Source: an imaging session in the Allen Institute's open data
# At the top of visual cortex, each kind of stimulus has its own cast of cells

In one hour, a mouse watched stripes, spots, photographs and a film. Each time the kind of stimulus changed, the strongly active cells in the top of its primary visual cortex fell nearly silent, and other cells mixed in among them took over. When a stimulus returned, up to 45 minutes later, so did its cells. Knowing how active a cell was during photographs said nothing about how active it would be during the film.

The screen chose which cells fired, but the animal had a large say in how much. Running tripled some responses and raised others by only a third. A shift of the eye by about 14 degrees more than doubled the response to a small patch of stripes. Stripes covering the whole screen, the classic stimulus for this area, produced hardly more total activity in the resting mouse than a blank screen.

## The tissue and the experiment

Primary visual cortex receives the eye's signals through the thalamus, mainly in layer 4. Excitatory cells in layers 2 and 3 combine that input with signals from their neighbours, from inhibitory cells and from other areas, and send the result on through the cortex. This session sampled the uppermost of those cells, where the nearly empty layer 1 gives way to layer 2. Earlier work found that cells at the top of layer 2/3 respond to stripes less often and less strongly than deeper ones (O'Herron and colleagues, 2020).

The mouse was a 108-day-old male whose excitatory neurons made the calcium indicator GCaMP6s. It was head-fixed, free to run, and had no task. Six planes, 50 to 130 micrometres deep, were each imaged six times a second. Many cells appeared in more than one plane, and the 1,128 detected outlines amounted to about 756 neurons. Only 56 of them were assigned to the top two planes. "Activity" below means firing inferred from calcium, which favours bursts, misses many single spikes and includes some background noise.

The screen showed drifting stripes (gratings), either full-screen or in a 30-degree patch, as well as scattered light and dark spots, 118 photographs changing three times a second, a separate loop of 12 photographs, a 30-second film played 30 times, and five minutes of plain grey. Compared with shuffled data, 22% of cells were tuned to the full gratings and 24% to the patches. Spots revealed a receptive field, the part of the screen a cell responds to, in 26%. Half the cells distinguished among photographs, and 64% followed the film. In all, 91% passed at least one test, though the weakest signals may come partly from surrounding tissue.

## Each stimulus recruits different cells

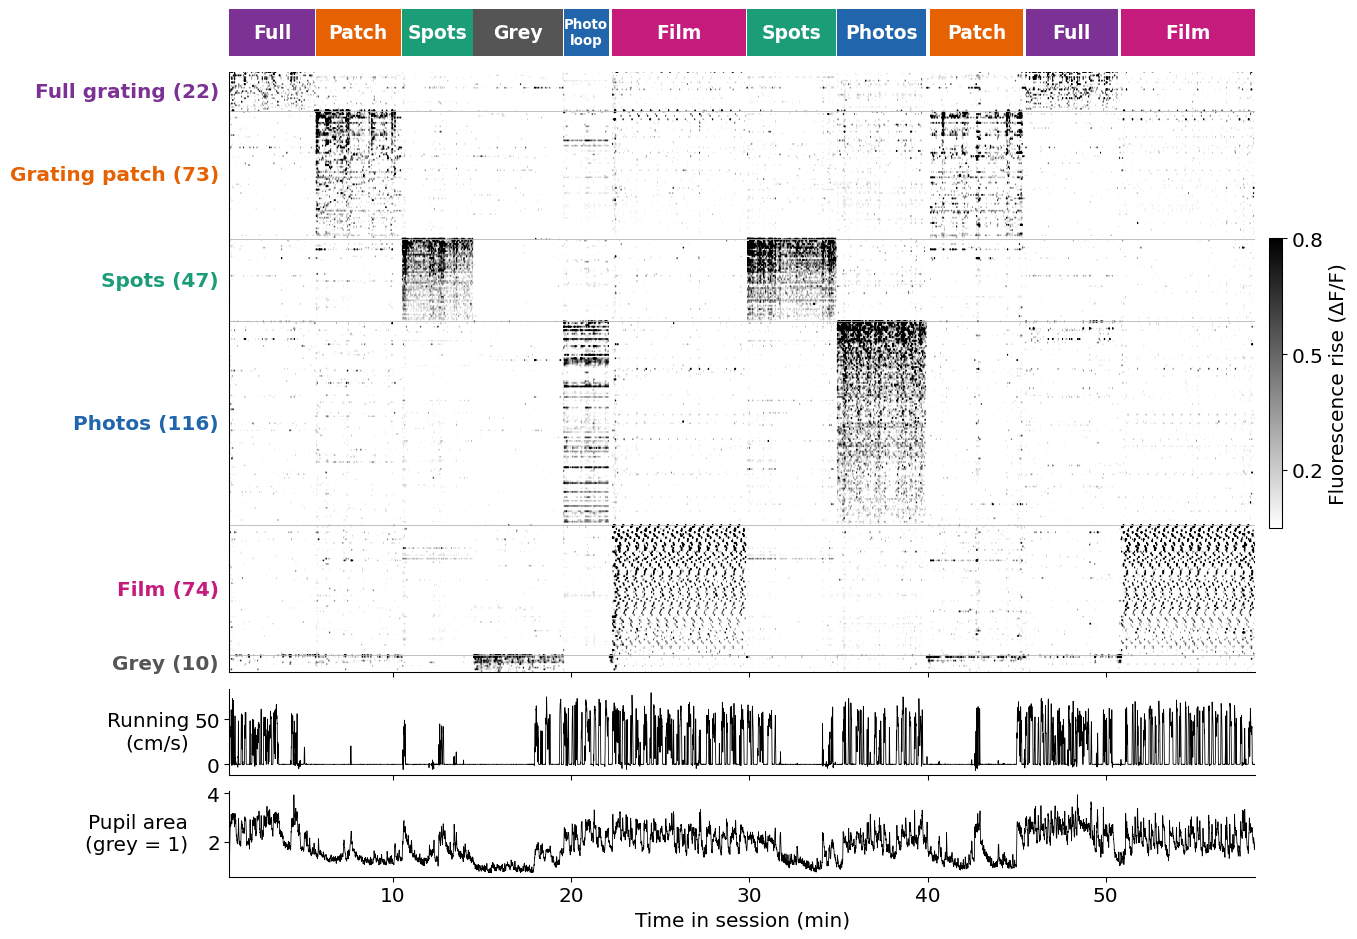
Each row in the figure is one cell, and dark marks are activity. The rows show the 342 cells, 45% of the population, that were at least twice as active under one kind of stimulus as under any other. Call each such group a cast. Photographs had 116 cells, the film 74, the patch 73, spots 47, full gratings 22 and the grey screen 10. The 12-picture loop strongly engaged about two fifths of the photograph cast.

Membership was judged on the first half of each stimulus's screen time, and 96% of members kept their favourite in the second half. Under other stimuli, the five visually driven casts fell to between 6% and 26% of their preferred level. At any instant during visual stimulation, only about 1% to 2% of all cells showed a large calcium signal, meaning a rise in fluorescence of more than half.

The division shows up without sorting cells into groups. Across all 756 cells, activity during one half of a stimulus predicted activity during its other half, with correlations of 0.70 to 0.96. Between different stimuli the correlation averaged 0.03. Between photographs and film, both natural scenes, it was about −0.05. The pattern held when the mouse was standing still, and the return of the grating, spot and film casts after long gaps rules out slow drift of the tissue.

A correlation near zero means that the casts are drawn roughly independently. They need not exclude one another: when few cells respond strongly to anything, few will respond strongly to two things. Many cells also carried weak signals about stimuli other than their favourite. A large survey of mouse visual cortex likewise found that responding to one kind of stimulus poorly predicts responding to another (de Vries and colleagues, 2020).

The probable mechanism is a high threshold. On this view each cell receives broad input, but under strong inhibition it bursts only when the size, pattern and timing of a stimulus all suit it. The indicator's bias toward bursts would sharpen the division further. The spot cast illustrates the practical consequence. Of its members, 98% had a mappable receptive field, against 14% to 22% in the other visually driven casts. A map made with spots describes a particular minority of this layer.

## Film cells mark moments, while photograph cells respond to many pictures

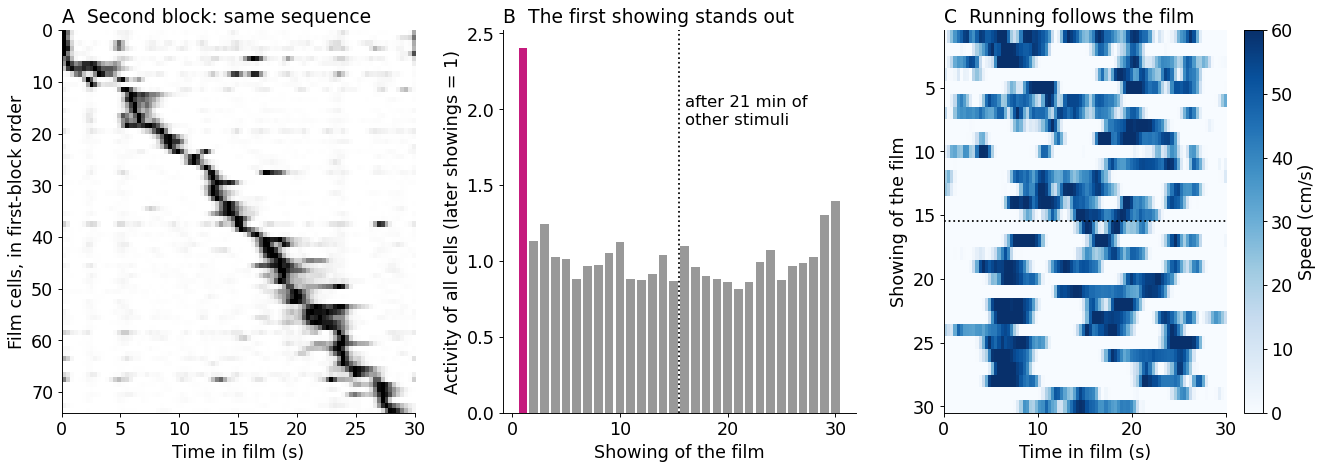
The film cells fired in a fixed sequence (panel A). A typical cell was active for about 1.7 seconds of the 30. In the second block of showings, 21 minutes after the first had ended, 88% peaked within a second of their earlier time, and they answered their moment on 92% of showings. Patterns from the first block let the whole population identify the moment in the second block to within a second 98% of the time, against about 8% by chance. This worked whether the mouse ran or stood.

The sequence argues against reading the casts as cell types. The cells active in one half of the film were unrelated to those active in the other half, with correlations of 0.00 to 0.08. A different film would probably recruit a different cast.

Photograph cells behaved otherwise. Two 15-second stretches with no picture in common recruited much the same cells, with correlations of 0.57 to 0.71. These cells were still selective, since their best tenth of the pictures accounted for 56% of their activity on separate trials. One guess is that they need abrupt changes of image, which the photographs supplied constantly. Another is that a stream of photographs simply samples many more patterns than a slowly changing film does. The session cannot separate the two.

## The first showing of the film is unlike the rest

On its first showing the film evoked 2.4 times the activity of later showings (panel B). The excess was shared by 93% of cells, and 284 cells gave a large calcium signal, against a usual 139. It was three- to fourfold during the first ten seconds and had almost gone by the second showing, which reached 1.1 times the later level.

The mouse ran during most of that first showing, but allowing for running and pupil size still left a 2.2-fold excess. The first showing after the 21-minute break reached only 1.1, but the mouse began it standing still with a small pupil. Its first ten seconds were 1.5 times the same moments in other still showings.

Other stimuli also opened with a burst. The first ten seconds of full gratings evoked about 3 times the activity of later running periods in the first block, and 1.6 times in the second. The two patch blocks opened at 1.9 and 1.7, with the mouse still and eye position allowed for, and the spot blocks at 1.3 and 1.5.

By comparison, the immediately preceding stimulus mattered little. A full grating that followed a similar orientation, after one second of grey, evoked 1.04 times the response of one that followed a dissimilar orientation (95% interval 0.93 to 1.16). Patches gave 1.02. Photograph cells repeated their responses slightly better when the picture order was the same than when it differed (correlation 0.68 against 0.62). In 90% of them, an effective picture tended to raise activity during the next one, as lingering firing or calcium would.

A change of stimulus thus brought a brief surge, largest when the film and full gratings first appeared. A plausible cause is a burst of neuromodulation, triggered by an unexpected scene, that briefly lowers the threshold for most cells. This is a guess resting on a few openings, and the mouse may have seen the film on earlier days.

## In the still mouse, full-screen stripes add almost no net activity

Take the population's average activity on the grey screen as 1. With the mouse still, full gratings produced 1.09, against 1.03 for the grey screen in the same state. The same stripes confined to a patch produced 2.35, and 90% of cells were more active with the patch. Arousal does not explain the difference, because at similar pupil sizes the values were 1.04 and 2.49. Running raised both, to 1.9 and 6.0, though only 12 patch trials caught the mouse running.

The flat average hides real responses. The 22 cells of the full-grating cast rose to about seven times their grey level, while most other cells stayed level or fell. Counting all trials, which for full gratings were mostly running ones, nearly as many cells were tuned to full gratings as to patches, 164 against 185. Only 52 were tuned to both, and they kept their preferred orientation, with a median difference of 7 degrees. Enlarging the stripes changed which cells answered as well as how strongly.

This is most likely surround suppression, the weakening of a response by stimulation around the receptive field, although the patch's edge lay near these cells' fields and may have added drive of its own. Other work has traced part of surround suppression to somatostatin-expressing inhibitory cells, which pool excitation from a wide area of layer 2/3 (Adesnik and colleagues, 2012). They are the likely agents here, but were not recorded.

## The position of the eye sets the response to a patch

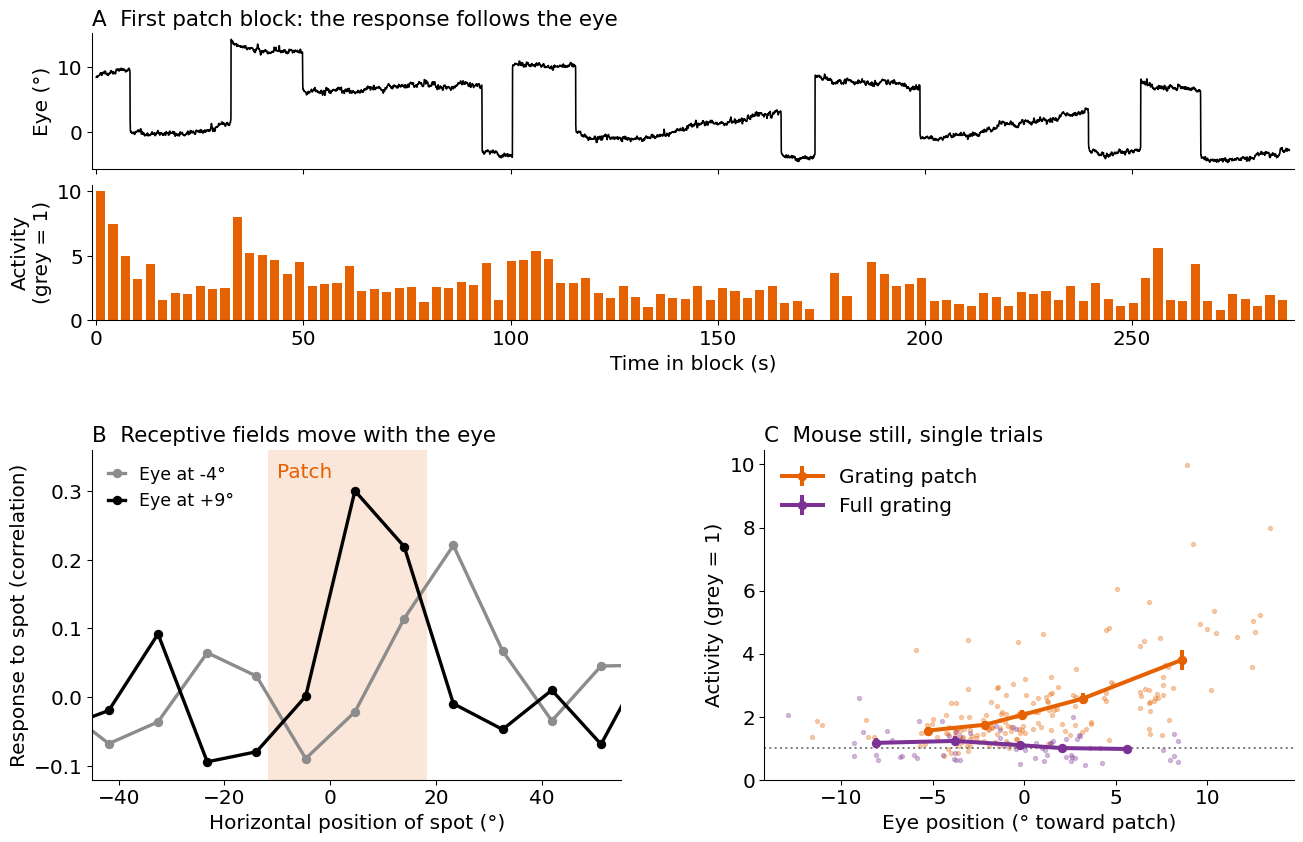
Even at rest the mouse moved its eye, holding one position for seconds to tens of seconds and then jumping to another (panel A). The cells' receptive fields moved across the screen with it (panel B), and that movement provides the approximate scale in degrees used here. At the usual eye position the fields were centred about 14 degrees from the middle of the patch, close to its rim. A glance one way carried them into the stripes, and a glance the other way carried them out.

Across 177 trials without running, population activity rose from 1.6 in the fifth of trials with the least favourable eye position to 3.8 in the most favourable fifth (panel C). Eye position predicted 45% of the variation in the size of the population response on held-out trials. Neither pupil size nor the direction and spacing of the stripes predicted any of it. All seven jumps toward the patch raised the next response, on average 2.2-fold. Jumps away were less consistent, lowering it in seven cases of eleven.

The cause is almost certainly the shift of the image on the retina. The relation survived the removal of trials near an eye movement. It was absent in the grey intervals between patches, and full gratings, which cover the fields wherever the eye points, showed no such rise.

Eye position also accounted for an apparent habituation. Patch responses were 30% smaller in the second block than in the first, but the eye then sat about 5 degrees further from the patch. At equal eye positions the two blocks were the same. Much of what looked like noise or fatigue in these cells was a faithful report of a changed retinal image.

## Running amplifies responses to some stimuli far more than others

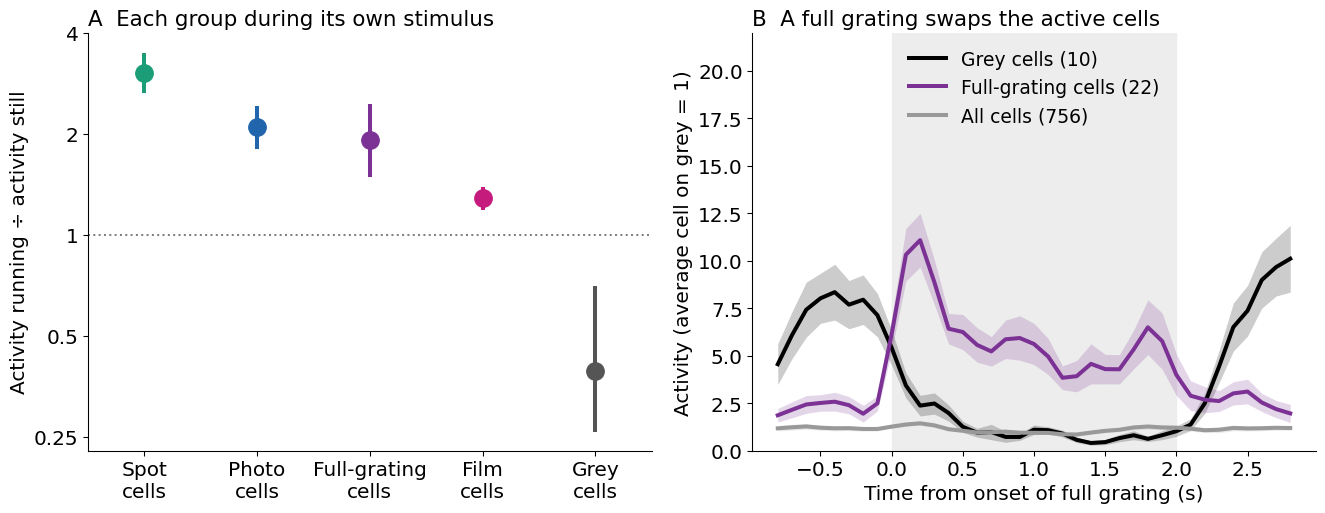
The mouse's behaviour went with the stimulus. It ran 49% of the time during full gratings, photographs and film, but only 12% during patches, spots and grey. Its running even became locked to the film (panel C of the film figure). In the second block it ran 69% of the time between seconds 5 and 9, and only 8% of the time in the six seconds around each restart. Vision and movement were therefore entangled in this animal.

During their own stimuli, running multiplied the activity of spot cells by 3.0 (95% interval 2.6 to 3.5), photograph cells by 2.1 and full-grating cells by 1.9 (panel A above). Patch cells roughly doubled on their few running trials. Film cells gained only 1.3 (1.2 to 1.4) when the same moments of the film were compared. In the brief periods when pupil size was similar during running and rest, spot and photograph cells still doubled their activity, while film cells gained only about 1.2.

These differences may belong to the stimuli rather than the cells. During the film, the weak activity of spot cells also rose only about 1.3-fold. Saturation of the indicator is an unlikely cause, since the weakest film cells gained no more than the strongest.

On the grey screen, running did not raise population activity at all. The ratio was 0.8 (0.65 to 1.04), from 39 seconds of running. This argues against a movement artefact or a purely motor signal, and suggests that running scales up visual drive that is already present.

Running is known to increase visual responses in this area (Niell and Stryker, 2010). One proposed route is through VIP-expressing inhibitory cells, which are active during running and inhibit the somatostatin cells. Running boosts VIP responses to small stimuli, but somatostatin responses to large ones (Dipoppa and colleagues, 2018). That could explain why small spots gained more here than the film did.

## The blank screen has a few cells of its own

Ten cells, 1.3% of the population, preferred the grey screen. In the half of the grey period not used to identify them, they were six times as active as the average cell, with one cell supplying about a third of the total. Spots, photographs and film held them to about a fifth of that level, and about half of them came back on in the short grey pauses between later blocks.

With the mouse still, a full grating cut the group's activity to 16% of its level in the preceding gap, and it recovered about half a second after the stripes vanished (panel B above). Running on the grey screen appeared to reduce it too, to about 0.4, but the running came late in the grey period and this estimate is fragile.

Cells suppressed by contrast are a known minority in the visual system, and in this cortex many are VIP inhibitory cells (Millman and colleagues, 2020). The ones here carried an excitatory label. They may be tonically driven cells that are silenced by the inhibition any pattern recruits, or they may inherit the property from the thalamus. Either way, part of this layer's "spontaneous" activity comes from cells for which a blank screen is the best stimulus on offer.

## The casts are intermingled and nearly silent at rest

If each cast were a tightly interconnected group, its members might fire together without a stimulus. Instead they hardly fired at all. During four minutes of stillness on grey, only 14% of the cells in visually driven casts gave even one large calcium signal. The correlation between two members of the same cast averaged 0.043, as it did between members of different casts, and it reflected a faint fluctuation shared by the whole field. So short and quiet a period says little about how the cells are wired.

The casts did not occupy separate territory. Two cast members had a 23% to 25% chance of belonging to the same cast at every separation from 10 to several hundred micrometres, and chance was 24%. The mix did not change detectably with depth. Proximity left only a faint trace: resting correlations fell from 0.050 for near neighbours to 0.036 beyond 200 micrometres. Film responses were slightly more alike within 25 micrometres (0.13) than further apart (0.08 to 0.09), a range over which stray light from shared tissue could contribute.

In this one session, the top of layer 2 held a finely mixed reserve of cells that were quiet most of the time, nearly half of them with a dependable favourite stimulus. The image on the retina selected a few of them, and running and the first appearance of a scene adjusted how strongly they answered. Whether cast members excite one another, whether a cell stays in the same cast over days, and whether the casts send their signals to different places all remain open.

